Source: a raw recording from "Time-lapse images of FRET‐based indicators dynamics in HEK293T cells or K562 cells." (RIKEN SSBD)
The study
Clustered protocadherins are cell-surface adhesion proteins involved in neuronal self-recognition. The authors place a FRET donor or acceptor in the protocadherin ectodomain and test binding between cells, comparing original with optimized linkers and matched with mismatched pairs.

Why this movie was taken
It is one of several recordings of a matched pair with optimized linkers. Two separately transfected live human HEK293T populations were mixed and imaged 24 h later. One carries a γB2γA3 chimera (mouse γB2 with EC2-EC3 from γA3) with mTurquoise2 in EC1; the other carries the same chimera with Venus in EC5. Both lack the intracellular domain. Top panel, cyan: donor, 405 nm excitation. Bottom, yellow: acceptor excited directly at 515 nm, not a FRET channel. Both show the same 27.6 x 7.2 µm field in one confocal plane (0.046 µm per displayed pixel, raw 0.138). 60 frames, about 1.05 s apart, 0 to 62.0 s. Between frames 10 (9.5 s) and 11 (10.6 s), a 515 nm pulse was aimed at an undrawn 2.8 µm circle, about 74% from the left and 46% from the top of each panel, to bleach Venus. Lightly smoothed; fixed contrast per channel; no drift or fading correction.

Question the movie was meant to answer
Does donor or acceptor signal at the targeted contact change after the pulse, and how does each behave there and elsewhere over the following minute?

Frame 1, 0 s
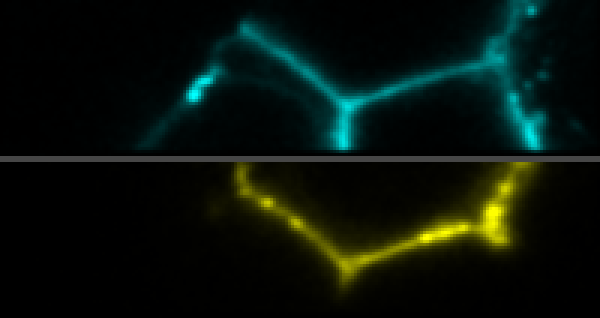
These HEK293T cells are held in contact by a matched γB2γA3 protocadherin. In clustered protocadherins generally, EC1-EC4 of molecules on opposing membranes pair antiparallel, with EC2-EC3 largely setting specificity. That pairing should bring mTurquoise2 in one cell's EC1 close to Venus in its partner's EC5, so a bound donor passes energy to Venus and dims. Destroying Venus should release that quenching, while Venus return would report how freely unbleached molecules move in.

Before the pulse, both proteins have reached the cell surface. They coincide along the zigzag border, which is probably where a Venus cell above meets mTurquoise2 cells below. The borders running down from the central junction and from the right-hand junction carry mainly donor, as expected where donor cells touch each other, and donor puncta near the right-hand junction may be vesicles.

Venus is concentrated in patches, including the stretch to be bleached just left of the right-hand junction, whereas donor there is modest and more even. Such patches could be clustered trans complexes, but folded membrane or uneven delivery would look similar. The modest donor signal fits quenching but cannot show it, because local donor amount is unknown; the pulse supplies that test.

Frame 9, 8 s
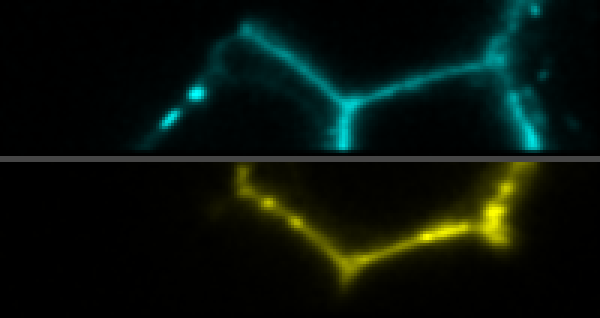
A compartment rich in donor protocadherin is being remodelled at the left border, while the adhesive contact itself holds steady. The elongated mTurquoise2 body leaves a small piece behind toward the upper corner by 3 s, which fades by 7 s. The body then stretches and resolves by 7 s into two parts, one staying put as the other moves along the border at roughly 0.4-0.6 µm/s. That speed suits a motor-driven endosome or secretory carrier running just beneath the membrane, probably dividing, though two overlapping vesicles drawing apart would look the same. It has no matching Venus, as expected for cargo inside a donor cell. The puncta near the right-hand junction also shift and drop out, which supports their being vesicles.

Along the shared contact, the Venus patches keep their place and donor stays level to within a few percent, while Venus loses about 6% through repeated imaging. This gives the pulse a stable donor baseline, but it does not show that molecules are immobile, since balanced exchange would look equally steady.

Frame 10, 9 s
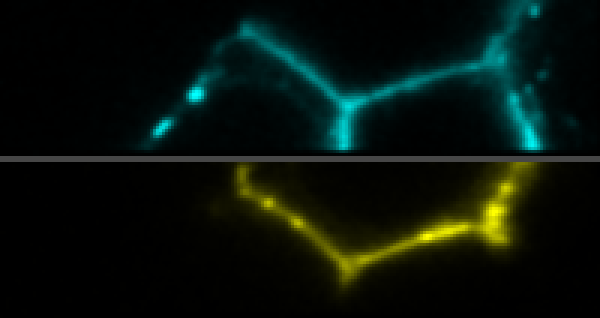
The donor-rich carrier keeps travelling along the left border, away from the compartment it separated from. It covers nearly 0.6 µm in this one-second step and remains elongated along its path, while the rounder body stays put, so the gap between their centres widens to about 2.2 µm. One sustained direction fits transport along a cytoskeletal track better than free diffusion, though the track is unlabelled. The stationary body now has a dim donor-bearing extension toward the upper corner. This may be a membrane tubule or another carrier passing through focus, and a single frame cannot tell which.

The adhesive contact is unchanged. The Venus patches beside the right-hand junction hold their place, and donor there remains modest and even. This is the last state before the pulse, so a later local loss of Venus or gain of donor can be judged against a steady contact, whereas the left border is unsuitable as a donor reference because of its traffic.

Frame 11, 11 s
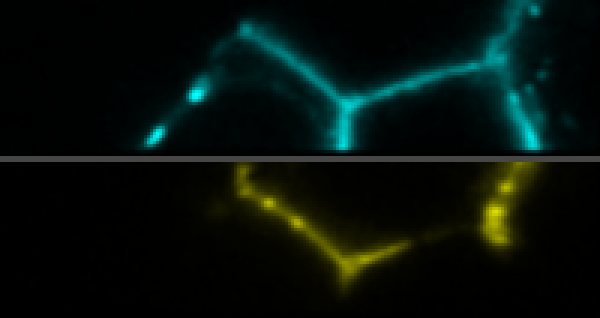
The pulse destroys Venus along the targeted contact and donor brightens there at once, as expected if bound mTurquoise2 had been passing energy to Venus. Venus falls to about a tenth over roughly 3 µm, including its bright patches. Within the same one-second step donor in the centre of that stretch rises by about 19%, against a pre-pulse scatter near 1%, while donor on unbleached contact changes by about 1%. The gain tapers off where the Venus loss ends, and donor-bearing membrane stays continuous, so release from quenching fits better than membrane movement. It corresponds to an apparent energy transfer of about 16%, averaged over bound and unbound donor. Pulse light can brighten some cyan proteins directly [PMC3072413], but in two mismatched recordings from this dataset donor shows no comparable lasting gain after a similar bleach.

The still-distinct edge toward the central junction shows that unbleached Venus has not substantially refilled the gap. The Venus cluster at the right-hand junction survives but loses about a quarter of its signal, probably from stray pulse light or exchange with the bleached stretch.

Along the left border, the carrier moves on another 0.4 µm or so, showing that trafficking there continues.

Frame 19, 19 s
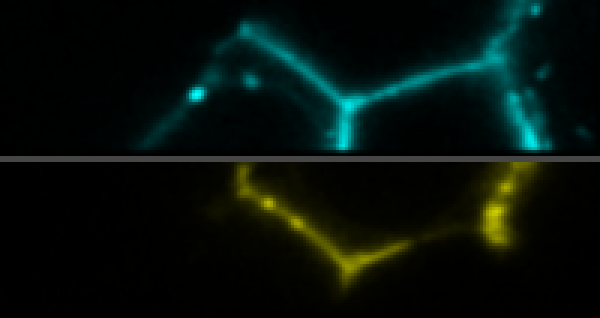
The adhesive contact keeps its bleached gap and its brighter donor, so Venus protocadherin exchanges little along it over these eight seconds and the freed mTurquoise2 is not quenched again. Donor in the gap stays about 20% above its pre-pulse level. After allowance for imaging fade, Venus regains only about 3% of its original signal, mostly within the first few seconds, which suggests a small mobile pool or Venus recovering from a dark state. The edge toward the central junction stays in place. A freely diffusing membrane protein (typically 0.1-0.3 µm²/s in other cells) would spread 1-2 µm in this time and blur that edge, so most Venus molecules are held or slowed. Trans binding and clustering could do this, but mismatched pairs in this dataset refill similarly little, so retention alone does not report matched binding. The Venus cluster at the right-hand junction also holds nearly steady, making stray pulse light likelier than continuing exchange as the cause of its earlier dimming.

Donor trafficking continues at the left border. The moving carrier leaves the field by about 15 s. A dimmer punctum appears beside the stationary body at 14 s and travels at about 0.3 µm/s along a faint donor-bearing arc. It may have budded from the dim extension, though that persists, so it could also have been passing by.

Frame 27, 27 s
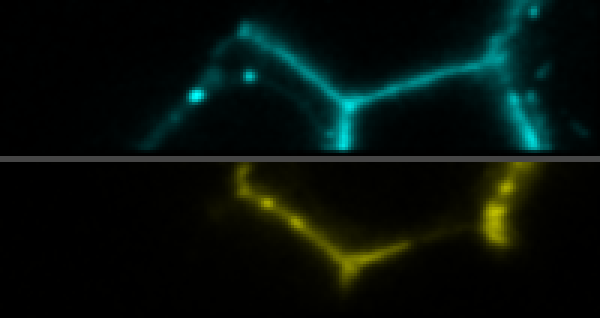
A donor-bearing carrier near the left border reverses direction, while the adhesive contact keeps its bleached Venus gap. The carrier creeps about 0.8 µm toward the central junction from 19 to 24 s, roughly 0.15 µm/s. It then returns through an intermediate position at 25 s, lies about 0.9 µm back by 26 s, and pauses. Slow advance, quick return and pause would fit a vesicle pulled by opposing motors, such as kinesin and dynein. The returned punctum is brighter and more compact, probably from better focus; a second vesicle replacing the first is possible but less likely given the intermediate position. The round body beside it stays put, probably tethered or docked.

About 17 s after the pulse, Venus has still barely re-entered the gap, and the edge toward the central junction remains in place. Donor in the gap holds its gain of about 20% while unbleached contact stays close to its starting level. The freed donors therefore still lack working Venus partners, as expected if bleached Venus molecules are not being exchanged for fluorescent ones.

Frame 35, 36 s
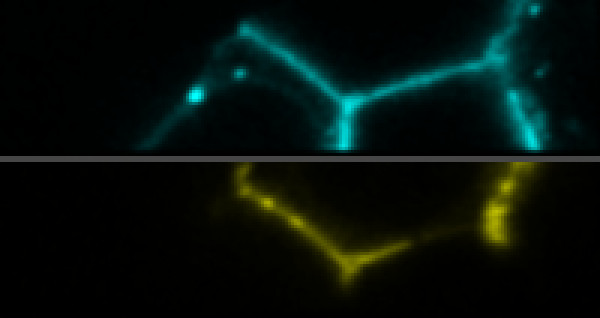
The contact holds its Venus protocadherin almost in place: about 26 s after the pulse the bleached gap remains, and its edge toward the central junction has not visibly advanced. An edge this stable suggests an effective mobility of roughly 0.01 µm²/s or less for most of the visible Venus. Because these constructs lack the intracellular domain, tethering through it cannot explain the retention. Extracellular binding could; in other work, trans pairs joined by cis contacts near the membrane build extended zipper-like assemblies [PMC8901172]. Same-cell assembly or crowding may contribute as much, because mismatched pairs in this dataset also refill little. Venus outside the gap fades from imaging and hides only a recovery of a few percent. Donor in the gap remains about 20% brighter than before the pulse, so the loss of quenching persists with the loss of Venus.

In the donor cell near the left border, the small carrier shifts about 0.3 µm toward the stationary body by 28 s, pauses until 33 s, then creeps about 0.1 µm and dims. Intermittent transport or tethering would fit, with the dimming perhaps reflecting movement out of focus. Donor puncta beside the right-hand border also rearrange, so vesicle traffic continues while the contact stays fixed.

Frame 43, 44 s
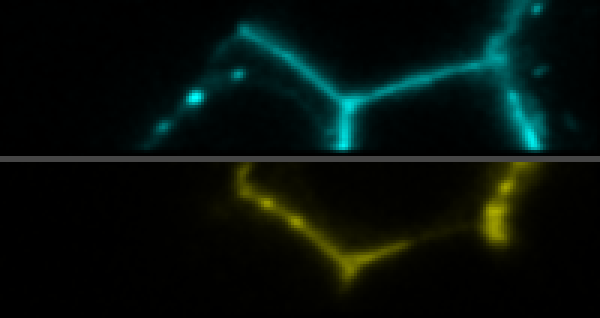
A donor-rich compartment at the left border appears to send out a second carrier. The stationary body begins to stretch along the border by 39 s and has a tail just over 1 µm long at 40 s. By 41 s an elongated piece lies separate, about 1.8 µm from the body's centre. It rounds up near 2 µm by 43 s and then stalls. Slow stretching, abrupt release and a pause suggest a membrane tubule pulled out by motors and cut, as in endosomal sorting. The piece leaves in the same direction as the first carrier, which makes repeated budding from one compartment likelier than a chance overlap of vesicles, though neither motors nor fission machinery are labelled. It carries no detectable Venus, so it is probably the donor cell's own protocadherin.

The adhesive contact still holds its Venus gap about 34 s after the pulse, and donor there stays about 20% above its pre-pulse level. This traffic is therefore not visibly altering the contact, where mTurquoise2 remains released from quenching.

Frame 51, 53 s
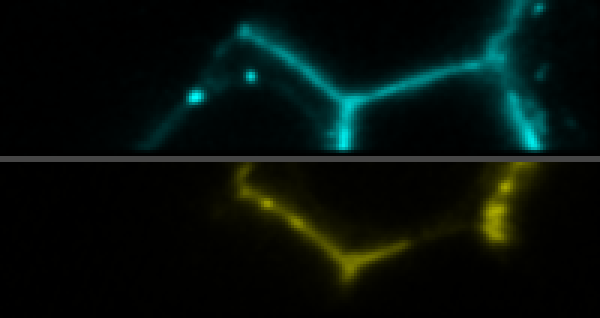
The Venus protocadherin still hardly re-enters the bleached contact about 43 s after the pulse, which fits a slowly exchanging population. The gap's edge toward the central junction stays sharp, and donor in the gap remains about 20% above its pre-pulse level, so unquenched donors are still not meeting fluorescent Venus. Outside the gap, both Venus patches between the upper corner and the central junction keep their place and nearly their contrast against the neighbouring membrane. All of this Venus dims together, as imaging fade would produce, so these clusters show no sign of dispersing or being internalised.

In the donor cell, the second carrier dims almost in place by 45 s and is gone by 47 s. It may have left focus or fused with the plasma membrane, but no clear spread of donor marks fusion. The smaller carrier advances about 0.6 µm toward the central junction in steps, then pauses from about 49 s, consistent with intermittent transport. The stationary body remains compact.

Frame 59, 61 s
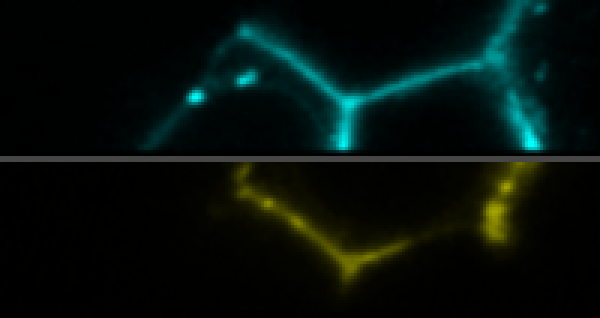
A second donor-rich compartment probably joins the small paused carrier in the donor cell near the left border. The carrier is round at 53 s and dims slightly at 54 s. By 56-57 s a second lobe appears on the side facing the stationary body, about 0.5 µm away, and the pair stays together to 61 s. The first lobe remains while total donor signal nearly doubles, so a vesicle arriving or coming into focus fits better than one vesicle merely stretching. Tethering before fusion is possible, as is a growing tubule; no fusion is visible. Beyond the right-hand border, a dim donor punctum fades out by 60 s.

About 50 s after the pulse, only a faint Venus thread spans the gap; allowing for fade, about 5% of the lost signal has returned. The edge toward the central junction has neither advanced nor clearly softened, so Venus protocadherin remains largely held at the contact. Donor in the gap is still almost 20% above its pre-pulse level, as expected while the bleached Venus is not replaced.

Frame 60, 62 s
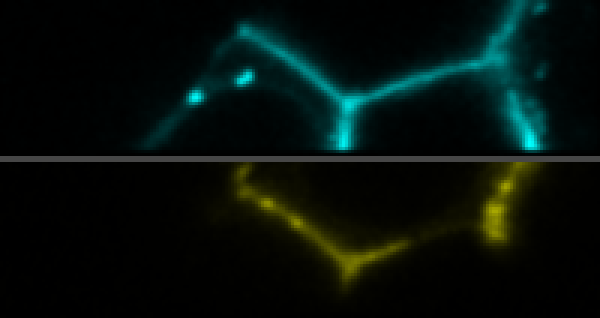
The contact ends the recording much as it was after the pulse, about 51 s later. Venus protocadherin still reaches its old edge on the central-junction side, and only a faint thread crosses the gap, so most visible Venus remains held or very slow to exchange. mTurquoise2 in the gap is still about 17-18% brighter than before the pulse, whereas unbleached contact is only about 3% brighter. The lasting local gain, present wherever Venus was removed, supports energy transfer between protocadherins bound across the contact, and the small later sag could reflect slight Venus return, donor fading or membrane movement.

The two Venus patches between the upper corner and the central junction still stand out where they began, so these clusters outlast the minute despite general fading.

In the donor cell, the paired carrier remains two-lobed, with the lobes still similar in brightness. This fits two tethered vesicles or one elongated compartment, and shows no completed fusion.

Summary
Matched γB2γA3 protocadherins on two HEK293T populations meet at a shared contact, where trans pairing should bring donor mTurquoise2 close to Venus. Before the pulse (0-9.5 s), both proteins lined this contact, with Venus in patches and mTurquoise2 more even. By 10.6 s Venus had fallen to about a tenth along about 3 µm, and donor in the centre of that stretch had risen by about 19% while its membrane stayed continuous. Through 62 s the donor gain persisted, the Venus gap remained, crossed by a faint thread, and its edge toward the central junction moved by less than 0.1 µm. Most Venus protocadherin there therefore exchanges slowly, while Venus elsewhere faded modestly.

Near the left border, donor-rich compartments kept trafficking. One body split by 7 s, and the departing carrier left the field by about 15 s. The remaining body released a second piece at 39-41 s, which vanished by 47 s. A smaller carrier moved intermittently, reversed at 24-26 s, then became two-lobed from 56-57 s. The adhesive contact held its position throughout.

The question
Yes: both signals change at the target. Venus drops sharply between 9.5 and 10.6 s and, after allowance for fade, regains only about 5% of its original signal by 62 s. Donor rises by about 19% in the same step, stays near 20% above its pre-pulse level for most of the minute, and ends about 17-18% above it. Donor on unbleached contact changes by about 1% at the pulse and by about 3% by the end. The right-hand Venus cluster loses about a quarter at the pulse, probably from stray light; other Venus regions drop by only several percent, then fade gradually.

The place and timing of the donor gain fit dequenching, and so FRET across the contact, with an apparent efficiency of about 16% averaged over bound and unbound donor. Two other matched recordings show the same step (21% and 25%), whereas two mismatched recordings show no comparable lasting rise despite similar Venus loss. That argues against a direct effect of the pulse light on donor, though these are only a few recordings.

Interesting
1. Venus protocadherin stays put for 51 s without its intracellular domain. I am confident of slow exchange, but not of its cause: mismatched pairs in this dataset refill similarly little, so matched trans binding need not be what holds it. Same-cell cis assembly, binding to other partners, or crowding could suffice. Test by comparing recovery at contacts, at free membrane, and with trans- or cis-binding mutants.

2. Venus forms persistent patches where donor is not enriched. In the bleached stretch, donor was lower where Venus was about 1.7 times brighter, and after release from quenching it still did not match the Venus patches. Dense 1:1 trans complexes hidden by quenching are therefore unlikely there; same-cell assemblies, membrane folds or excess unpaired Venus fit better. Confidence is moderate; test with a membrane dye, quantified donor and acceptor, and super-resolution imaging.

3. One donor-rich compartment appears to release carriers twice, both leaving along the border in the same direction. This could be endosomal sorting or secretory transport of the donor cell's own protocadherin. I am fairly sure of the separations, less of fission rather than overlapping vesicles. Test with Rab5, Rab11 and secretory markers, volumetric imaging, and microtubule or dynamin inhibition.

